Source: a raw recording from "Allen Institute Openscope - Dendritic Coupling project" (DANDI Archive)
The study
Mice expressing GCaMP6f in layer 2/3 or layer 5 pyramidal neurons were habituated to Gabor-patch sequences and natural movies, whose patterns were violated in later sessions. A dual-beam two-photon mesoscope imaged two depths at once, to ask whether coupling between apical dendrites and cell bodies depends on how well visual input matches predictions.

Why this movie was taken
It is one recording of many, not chosen for what it shows; this session has no reversed movies. An awake, head-fixed male mouse (634402, Cux2-CreERT2;Camk2a-tTA;Ai93, 106 days old) watched natural movies in their habitual direction; area LM, layer 2/3. Brightening reports calcium rises with activity. Left panel: nominal depth 27 µm, aimed at apical dendrites (may include upper somata). Right: 173 µm, aimed at cell bodies. A bright cell can ghost at the same spot in the other panel. Movies: 'worms' 0.8-9.8, 10.8-19.8, 20.8-29.8 and from 40.8 s; 'Touch of Evil' 30.8-39.8 s; blank screen between. Mean running speed 0 throughout. 160 frames, 0-42.56 s, about 0.27 s apart, each averaging 3 raw frames (11.2 Hz); motion-corrected, denoised, fixed contrast set separately per panel, gamma 0.7. Scale not recorded.

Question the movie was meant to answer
Does fluorescence change in either plane, where and when, and is any change related to the other plane or to the movies?

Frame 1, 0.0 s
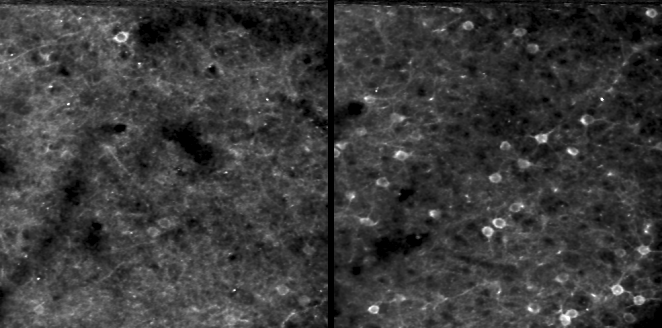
The tissue is superficial visual cortex, where Cux2-lineage layer 2/3 pyramidal neurons of area LM express GCaMP6f. Each cell body sends an apical dendrite toward the pia, where its tuft, in other work, receives largely feedback and long-range input, while basal and perisomatic dendrites receive more local and feedforward drive. Spikes and dendritic calcium events admit calcium, and GCaMP6f brightens within tens of milliseconds and fades over several hundred. The experiment asks whether the two compartments rise together as familiar movies play.

At 0.0 s the screen is still blank and the mouse is stationary. The shallow plane is mostly a felt of fine dendrites and axons, with a few resolved branches and dark gaps that are probably blood vessels. The deep plane holds a few dozen labelled somata, ringed because the indicator is largely excluded from nuclei. One bright shallow ring has no deep partner at its spot, so it is probably a genuine upper soma; several faint shallow rings, including a central pair, match bright deep cells and are probably ghosts. One frame cannot separate resting indicator level from activity, so this is only a baseline; shared flashes at the ghost positions will not count as coupling.

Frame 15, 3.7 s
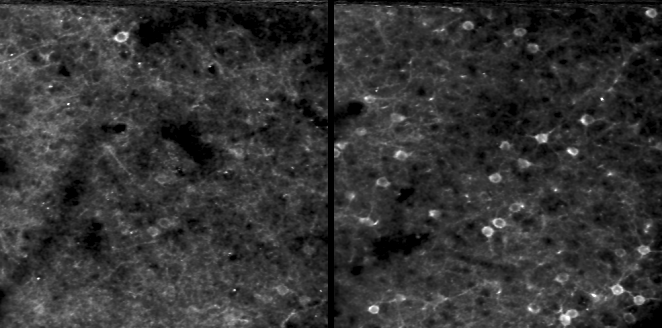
Two layer 2/3 neurons in the deep plane fire in this interval, one before the movie and one during it. A soma left of centre flares by 0.3 s with the screen still blank, is fading by 0.8 s and is near its starting level by 1.3 s. That fast rise and slower decay fits a brief spike burst followed by calcium clearance and GCaMP6f unbinding. 'Worms' started only at 0.8 s, so its onset cannot be the cause, and the burst is probably spontaneous. The shallow spot above it brightens in the same sample, most simply a ghost rather than tuft coupling.

An elongated soma beside the large vessel gap then fires during 'worms'. It is unchanged at 2.1 s, begins to brighten at 2.4 s and peaks at 2.7 s, 1.9 s after onset, brightest where a dendrite leaves it, and declines over the next second or two. One event cannot show visual drive.

Most other somata hold steady; sparse firing is typical of layer 2/3 elsewhere. The diffuse neuropil of both planes swells together to 2.7 s and dims by 3.7 s, by about a fifth in the shallow plane, while fine structure stays in place. That argues against a depth shift; shared neuropil calcium is possible, but crosstalk between planes or a changing background could contribute.

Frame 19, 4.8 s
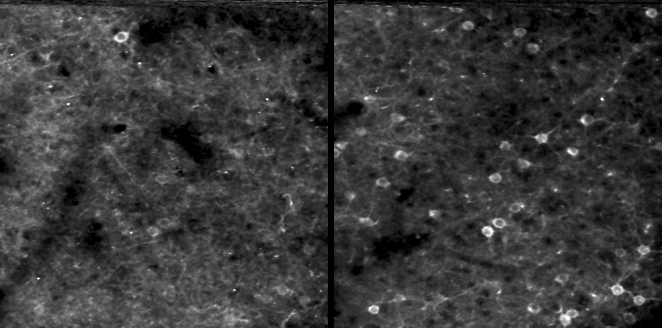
One deep-plane layer 2/3 neuron, the lower-left member of the central pair, probably fired a brief burst during 'worms'. Its soma begins to brighten at 4.0 s, peaks at 4.3 s and is fading by 4.6 s, while its close neighbour stays steady. The faint shallow ring at the matching spot brightens with it, which strengthens the ghost reading: this is the same cell's signal, not a tuft response.

A separate calcium event then appears in the shallow plane. A thin, curved process right of the central vessel, almost invisible until 4.6 s, lights up along its length at 4.8 s. No deep structure flashes at that spot, so this one is not explained as a ghost. It is probably a tuft branch carrying a local dendritic spike or a back-propagating signal, though an axon is possible. No visible link ties it to the soma that fired about half a second earlier, and one occurrence four seconds into the movie cannot establish visual drive.

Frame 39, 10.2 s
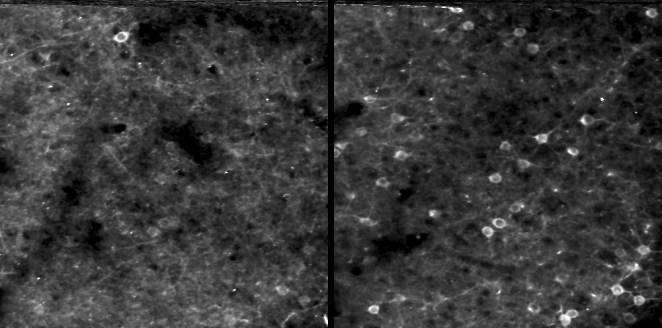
Several apical processes in the shallow plane carry calcium events during 'worms'. A thin branch in the upper left and a patch of neuropil below it brighten together from about 5.1 s, peak at 5.9 s (5.1 s into the movie) and are dark by 6.7 s. Neighbouring bright puncta hold steady, which argues against a depth shift. Their shared rise and fall fits one tuft invaded by back-propagating spikes or a dendritic calcium spike, although separate neurons sharing input are possible. No connection is visible, and no matching deep flash explains them as ghosts. Another thin process near the upper edge lights at 7.5-7.8 s. The earlier curved process had gone dark by 5.6 s.

The deep central-pair soma fires again, with a second peak at 5.4 s, 1.1 s after the first, and is back at rest by about 6.2 s. Nothing links it anatomically to the shallow branches.

As the movie ends at 9.8 s, two structures switch on. In the deep plane a cell and its processes among the lower-right somata brighten at 9.9-10.2 s, and in the shallow plane a process at the lower-right edge rises from 9.9 s and is bright by 10.2 s. Their neighbours stay in place, so motion is unlikely. Both could be responses to movie offset, or spontaneous. A soma at the deep plane's upper edge also brightens, though motion at the border could contribute.

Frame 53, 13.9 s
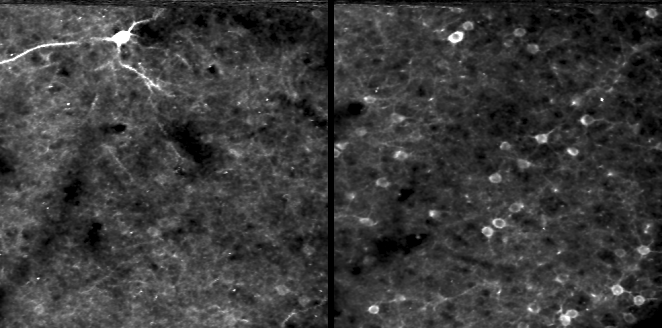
The upper layer 2/3 soma in the shallow plane gains calcium slowly from the start of the second 'worms' showing, then fires strongly. It climbs steadily from about 11.2 to 12.3 s and flares with its branches at 12.6-12.8 s. By 13.4 s the branches have dimmed while the soma stays bright, probably because thin dendrites clear calcium faster than a large cell body. From 13.7 s a larger event lights the long lateral branch and the forked descending one, fitting a stronger burst that back-propagates, although a dendritic spike could contribute. At this sampling, which compartment led is unresolved.

The deep ring at the matching spot flares in step, so it is most simply this cell's ghost, not coupling between planes. Visual drive is possible, but the cell did not flare at this point of the first showing. The upper-left branch active at 5.9 s stays dark during both flares, so it probably belongs to another neuron.

The shallow process at the lower-right edge, lit since the first movie ended, remains bright until 11.0 s and has faded by 11.5 s. A compact deep structure right of centre flickers at 11.0 s, just after onset. The lower-right deep cell had faded by 10.7 s, and most other deep somata stay largely steady.

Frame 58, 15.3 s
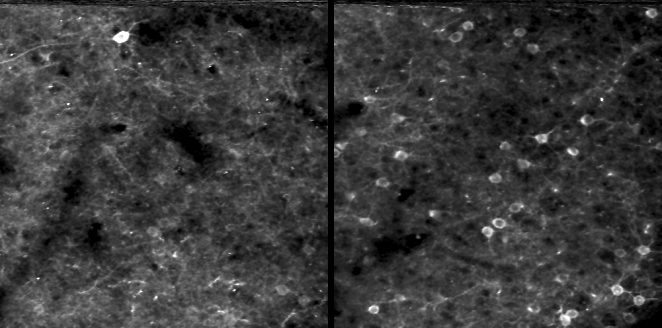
The upper layer 2/3 soma is recovering from its burst: calcium drains first from its thin dendrites, as their larger surface-to-volume ratio favours. The forked and lateral branches dim sharply by 14.5 s and are near rest by about 15.0 s, while the soma stays bright and its darker nucleus only begins to reappear at 15.3 s. Display clipping probably exaggerates that persistence, but the deep ghost, no longer clipped by then, is still about twice its resting brightness at 15.0 s, so somatic calcium really is slower to fall.

In the deep plane, a compact structure at the upper right brightens from 13.9 s, peaks at 14.2 s and fades by about 15.0 s, fitting a brief burst. The shallow spot above it rises and falls with it, most simply as a ghost, although a vertical dendrite crossing both planes could do the same.

A separate set of thin shallow processes near the lower edge lights up strongly at 15.0 s and remains bright at 15.3 s; some of them had already brightened weakly at 13.7 s. No deep flash matches them, so these are probably tuft branches, though axons are possible. Succession alone does not show coupling. The shallow events at a similar time in the first 'worms' showing involved different processes, so reproducible visual drive is not demonstrated.

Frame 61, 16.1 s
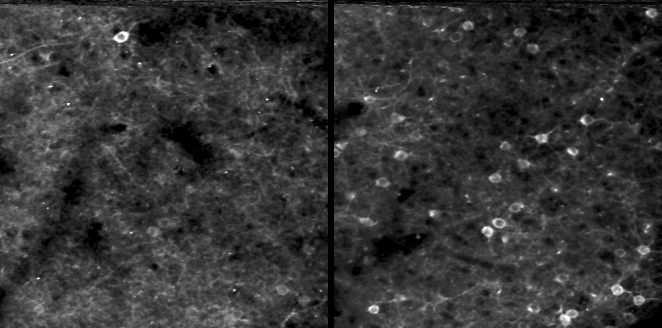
The shallow processes near the lower edge finish a shared calcium event while 'worms' is still playing. The scattered segments and the bright spot below the ghost of the central pair peak at 15.5 s, drop sharply by 15.8 s and are nearly gone at 16.1 s. Vessel gaps and neighbouring processes hold steady, so this is calcium clearance rather than a depth shift. The near-simultaneous rise and fall fits one tuft invaded by back-propagating spikes or a dendritic spike, though several branches or axons with shared input remain possible. No deep soma shows a matching time course.

The upper layer 2/3 soma keeps recovering, its dark nucleus now distinct. Its deep ghost shrinks to a faint outline by 16.1 s, when the soma is approaching its resting brightness, so calcium clearance from the cell body took about a second longer than from its branches. A small deep structure beneath the central pair brightens at 15.8-16.1 s; most other deep somata change little.

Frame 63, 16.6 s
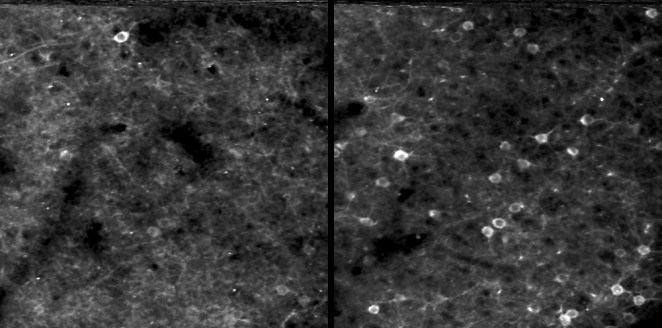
The deep layer 2/3 neuron at the left, which flared on the blank screen at 0.3 s, fires abruptly during the second 'worms' showing. Its soma is unchanged at 16.3 s, then fills brightly by 16.6 s, and the stub of dendrite leaving it brightens too. A rise within one sample fits a short spike burst, with calcium entering through voltage-gated channels in the soma and proximal dendrite. Neighbouring somata do not flare, so this is the cell's own activity rather than a population response.

The matching shallow spot brightens in the same frame as a compact, soma-sized patch without branches, most simply a ghost. The neuron's tuft may lie elsewhere in the shallow plane, but no branch there lights up clearly. It did not flare at the equivalent point of the first showing, about 6.6 s, and it has now fired both with and without a movie, so repeatable visual drive is not supported.

The upper layer 2/3 soma changes little, its recovery nearly complete. The small deep structure beneath the central pair, lit from 15.8 to 16.3 s, has lost its calcium by 16.6 s.

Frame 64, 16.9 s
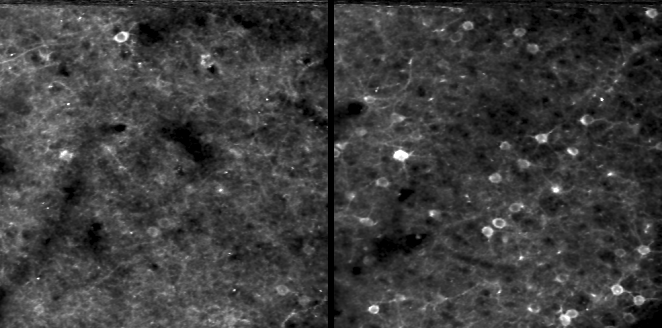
The left-hand deep layer 2/3 neuron is still loading calcium: its soma, already bright at 16.6 s, is fuller at 16.9 s and the short dendrites leaving it stand out more. A continued rise fits several spikes outpacing clearance. The matching shallow patch brightens with it, still most simply a ghost.

A separate calcium event appears in the shallow plane, where a lobed cluster beside the small upper vessel goes from near background to bright within one sample. No deep structure flares at that spot, so it is probably a local tangle of tuft branches or spiny dendrite, though axon terminals are possible. Its timing, about one sample after the deep soma's onset, is too loose to show coupling.

A compact deep structure right of centre, probably a small soma, also brightens. A point at the same shallow spot brightens in step, so bleed-through is likelier than tuft activity. Most other somata hold steady, so 'worms' evokes no population-wide response here.

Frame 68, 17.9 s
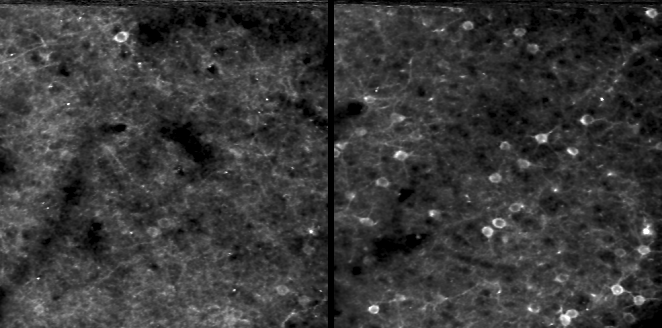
The left-hand deep layer 2/3 neuron has stopped firing and is clearing its calcium: its soma is much dimmer by 17.1 s and again ringed by 17.9 s, its shallow ghost fading alongside. The lobed shallow cluster beside the upper vessel also collapses by 17.1 s, so its calcium event was brief and probably confined to thin processes.

The compact deep structure right of centre stays bright through 17.1 s, with fine processes radiating from it, then shrinks to a point. That makes my "small soma" reading doubtful; an ascending apical dendrite cut crosswise, with oblique branches, now seems likelier.

A new event then begins near the deep plane's right edge, where a small irregular structure brightens at 17.7 s and flares at 17.9 s while the soma below it stays steady. It is probably a dendrite. A matching shallow spot lights up at 17.9 s, most simply a ghost, although a vertical dendrite crossing both planes could do the same. 'Worms' is still playing, but nothing here ties the event to it.

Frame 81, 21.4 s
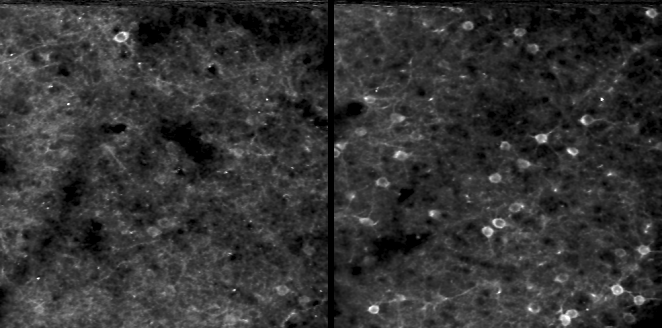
The left-hand deep layer 2/3 neuron resumes firing in short episodes, some of them outside the movie. Its soma refills modestly at 18.5 s and holds a plateau to about 19.3 s, dims by 20.1 s, then flares at 20.3 s, half a second after the screen went blank, though less strongly than at 16.9 s, and is ringed again by 21.4 s. Each rise fits spiking followed by calcium clearance. Firing during 'worms', here on the blank screen and also before the first movie makes frame-locked visual drive unlikely for this cell; spontaneous bursting is the simpler reading. The faint shallow patch at its spot at 20.3 s is again probably a ghost.

The dendrite-like structure at the deep plane's right edge loses most of its calcium signal by 18.5 s, leaving small puncta, and its shallow counterpart fades with it, so ghost and vertical dendrite remain indistinguishable.

Neither plane shows an obvious population-wide response to the offset or to the third 'worms' onset at 20.8 s. The shallow process at the lower-right edge, which lit as the first showing ended, stays dark after this second one, and the compact deep structure right of centre, which flickered just after the second onset, is silent at this third.

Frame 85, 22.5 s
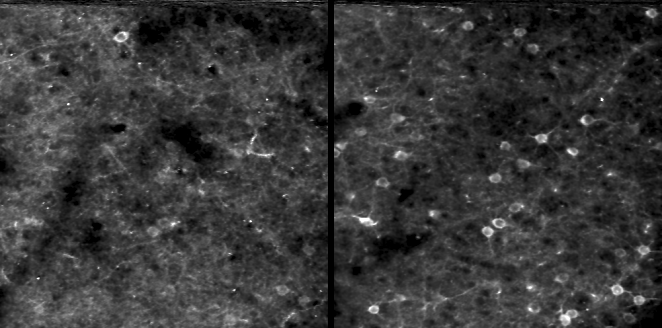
Calcium rises in both planes at once, about 1.7 s into the third 'worms' showing. The elongated layer 2/3 soma beside the large vessel gap flares again with its proximal dendrites by 22.5 s, fitting a spike burst. It began to fire at nearly the same delay in the first showing (1.6 s in, peaking at 1.9 s) but stayed silent there in the second, so unreliable visual drive is a real possibility. The shallow brightening at its spot is again probably partly a ghost.

A forked process right of the central vessel, barely stronger at 22.2 s, lights up along both arms by 22.5 s, with no deep match. It is not the process active at 4.8 s, which lies farther from the vessel and stays dark now. Scattered shallow segments near the left edge and centre brighten too, so several tufts or axons probably share this event. Those nearest the elongated soma could be its own tuft, but they did not light when it fired at 2.7 s, so any coupling is at best inconsistent. The forked process lies most of the field away and is a less likely member.

The upper layer 2/3 soma, which flared at this point in the second showing, stays steady.

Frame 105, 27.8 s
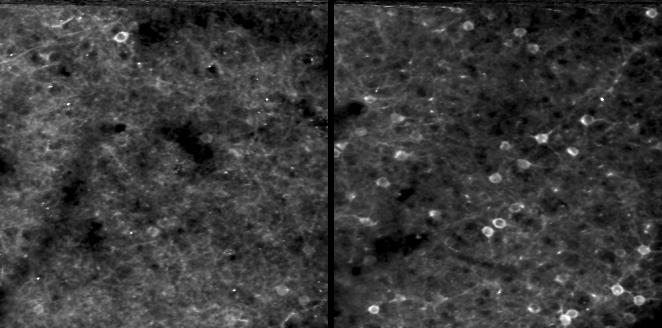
The third 'worms' showing replays much of the first. The lower-left member of the deep central pair bursts twice, at 24.4 s and 25.2 s, with a basal process lit, and has mostly cleared by 26.0 s; in the first showing it also fired a pair, at 4.3 and 5.4 s, so both pairs began about 3.5 s into the movie. The shallow ring follows in step, again as a ghost.

In the shallow plane, the forked process loses its calcium by 23.3 s, while the elongated deep soma is fading. The same upper-left branch and the patch below it that were active at 5.9 s then rise together, peak at 25.7 s, 4.9 s into the movie against 5.1 s before, and are dark by 27.0 s. The thin process near the upper edge lights at 27.6-27.8 s, 6.8 s in, as it did 7.0 s into the first showing. None did this in the second. Such a repeated order makes visual drive that fails on some showings more likely than chance coincidence. It also means that deep soma and shallow branches can share timing through the stimulus without being coupled. The upper layer 2/3 soma stays steady, so these branches probably belong to other neurons.

A brighter process near the upper edge flashes at 26.0-26.5 s, with a deep flash above it that could be bleed-through in either direction.

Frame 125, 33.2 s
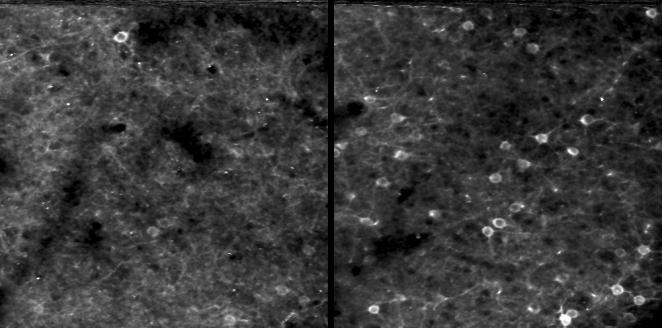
Activity stays sparse as 'worms' ends and 'Touch of Evil' begins. In the shallow plane, the process near the upper edge that lit at 27.6 s has lost its calcium by 28.6 s. A beaded deep process beside the large vessel gap then lights as a row of puncta at 28.6-28.9 s and has faded by 29.4 s. The beads suggest axonal boutons, though a thin dendrite is possible.

The shallow process at the lower-right edge switches on again as the movie ends: it rises at 30.0 s, is strongest at 30.5-30.8 s and is nearly dark by 31.6 s. It did the same from 9.9 s, after the first showing, but not after the second, so an offset response that sometimes fails is plausible. The compact deep structure right of centre flashes at 31.1 s, just after the new onset, as at 11.0 s. A soma at the deep plane's left edge flares at 30.5 s and is dim again by 31.3 s; it is far from the shallow process, so synchrony is no evidence of coupling.

The elongated deep soma fires at 32.7 s, 1.9 s into 'Touch of Evil', the same delay as in the first and third 'worms'. Its timing therefore follows movie onset in three of four trials but not the movie's title. A deep soma at the lower edge flickers at 31.6 s and fires at 32.9 s; the shallow patch at its spot is most simply its ghost.

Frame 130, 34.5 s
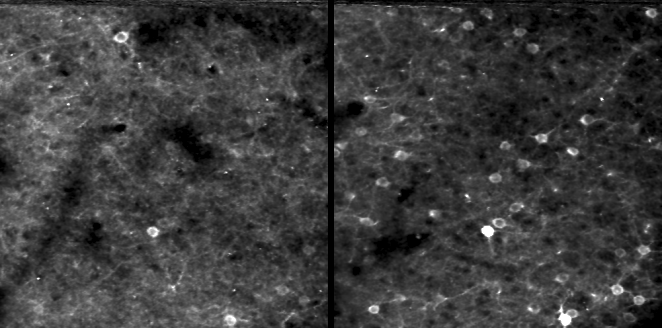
The lower-left member of the deep central pair fires again, this time during 'Touch of Evil'. Its soma is at rest at 33.5 s, saturated by 33.7 s with basal processes lit, and still full at 34.5 s, fitting a prolonged burst with calcium entry outpacing clearance. Its shallow ghost, less affected by saturation, climbs in steps to a peak at 34.3 s. The burst starts 2.9 s after onset, somewhat earlier than in the first and third 'worms' (about 3.3 s), so the response is not specific to that title. A smaller soma to its left also flares at 33.7 s and fades by 34.3 s, while the lower-edge cell fires again at 34.3 s and its dendrite brightens. Most others remain quiet.

In the shallow plane, a forked process below the ghost lights at 34.3 s and is dimming by 34.5 s, without a deep match, so it is probably a tuft branch. It trails the soma's first spikes by about two samples but coincides with the peak of its calcium, so invasion by the strongest spiking is possible. It stayed dark during the same cell's bursts at 4.3 s and 24.4-25.2 s, so coupling is not established. The upper-left branch active in the first and third 'worms' brightens more weakly from 34.5 s, while vessel gaps hold steady.

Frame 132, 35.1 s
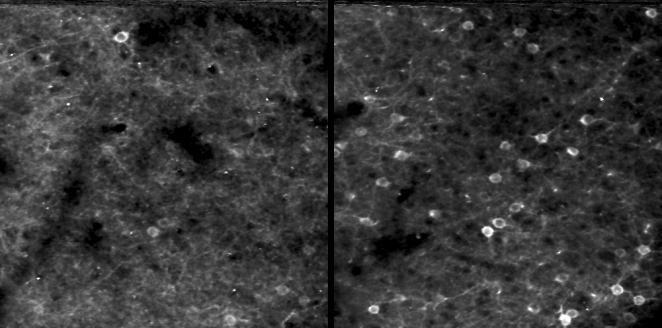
Both deep layer 2/3 neurons that burst during 'Touch of Evil' are now clearing calcium. The lower-left member of the central pair loses its saturated fill by 34.8 s and shows a dim nucleus again by 35.1 s, while the lower-edge cell and its dendrite fade but stay bright. Their shallow ghosts drop steeply within one sample, to faint rings, so calcium was already falling fast while clipping kept the deep somata looking full.

The shallow forked process below the central ghost is nearly dark by 34.8 s, a brief event typical of a thin branch. The upper-left segments part ways: the one nearer the small vessel fades by 34.8 s, while its neighbour brightens slightly, then fades by 35.1 s. Different time courses suggest separate branches or neurons rather than one uniform tuft event. No new soma fires, and the movie continues without a population-wide response. Some deep structures near the upper edge dim at 35.1 s, possibly from a small focal shift.

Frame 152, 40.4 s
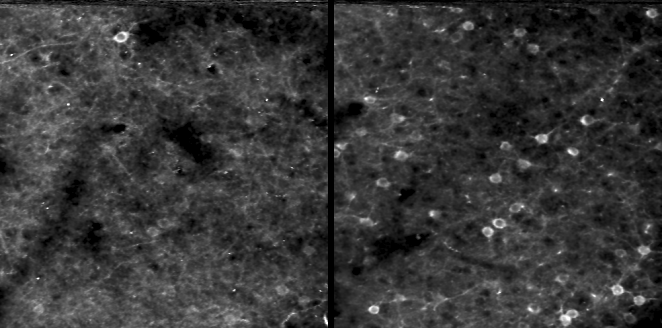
The layer 2/3 neurons that burst early in 'Touch of Evil' finish clearing their calcium, and brief single-cell and single-branch events follow. The lower-left member of the central pair is a plain ring by 36.9 s; the lower-edge cell spikes once more at 35.3 s before recovering, and their shallow ghosts fade with them. A shallow spot near the lower left flashes at 35.6 s, the forked process right of the central vessel lights weakly at 36.1 s, and a deep soma beside the central pair fires at 36.7 s. None of these has a matching event in the other plane.

The thin shallow process near the upper edge lights at 37.5 s, 6.7 s into the movie, against 7.0 and 6.8 s in the first and third 'worms'. The beaded deep process beside the large vessel gap is bright at 38.5 s and fading by 39.6 s, within half a second of its delay in the third 'worms'. An upper-edge deep soma also brightens at 38.3-38.5 s, though border motion could contribute.

On the blank screen, the shallow process at the lower-right edge rises from 40.2 s and is bright at 40.4 s. It has now switched on after the first, third and fourth movies but not the second. These same three trials share the earlier events, so one recurring sequence runs from onset to offset, and it does not sort by movie title. The upper soma's lateral branch is slightly clearer, too weakly to call a burst.

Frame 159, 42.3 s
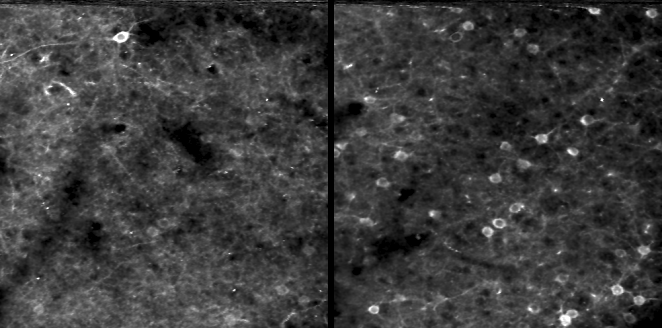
Calcium rises in several superficial processes about 1.2 s into the fourth 'worms' showing. An arched process in the upper left, a star-shaped cluster above it, a row of short segments toward the upper vessel and a patch farther down all brighten by 42.0 s, having been near baseline at 41.8 s; the arch is stronger still at 42.3 s. No deep flash matches them, and nearby vessel gaps hold steady, so these are probably tuft branches of one or more neurons, though axons remain possible.

The upper layer 2/3 soma gains calcium gradually, from about 41.2 s to 42.3 s, and its lateral branch is clearer by 42.3 s. It climbed in the same way over the same delay in the second showing, from 11.2 to 12.3 s, and not at all in the first, third or 'Touch of Evil'. That match makes chance less likely, but any visual drive is unreliable. No visible link joins it to the arch.

In the deep plane, the compact structure right of centre flashes at 41.0-41.2 s, about 0.2 s after onset, as it did at 11.0 and 31.1 s; each of these followed a trial that ended with the shallow lower-right process lit. That process is now nearly dark by 41.5 s. A soma at the upper edge and a structure near the left edge brighten by 42.3 s, where border motion could contribute to the first. Most somata stay quiet, and coupling between planes remains unproven.

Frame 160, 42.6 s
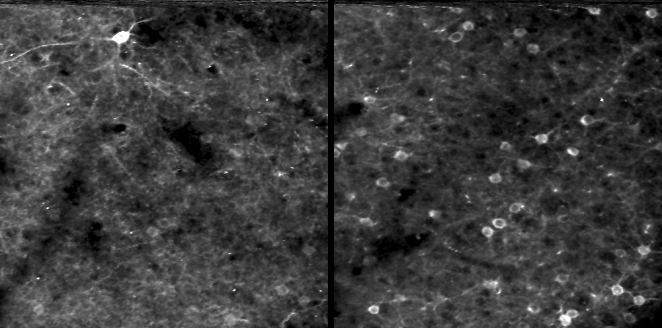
The upper layer 2/3 soma fires its second strong burst. By 42.6 s calcium fills the cell body, nearly hiding its nucleus, and lights the lateral branch, the descending trunk and the forked branches, while the deep ghost ring strengthens in step. This fits spikes back-propagating through the dendrites, although a dendritic spike could contribute. The flare comes about 1.8 s into 'worms', after the same slow climb and in the same sample as its 12.6 s flare in the second showing. Neither climb nor flare occurred in the first or third, so a time-locked response that is present on some showings only is the likeliest reading, though two events cannot exclude chance.

The arch and star-shaped cluster dim as these branches brighten, so they probably belong to another neuron or had a separate local event. A further shallow spot, well to the right of the central vessel, strengthens at the same time.

The elongated deep soma, which fired about 1.9 s into three earlier trials, is still silent at this delay, as it was in the second showing. In the deep plane, a small structure on the process near the lower edge brightens; most somata stay steady. The recording ends with sparse activity that recurs at fixed delays on some trials, and with no demonstrated coupling between planes.

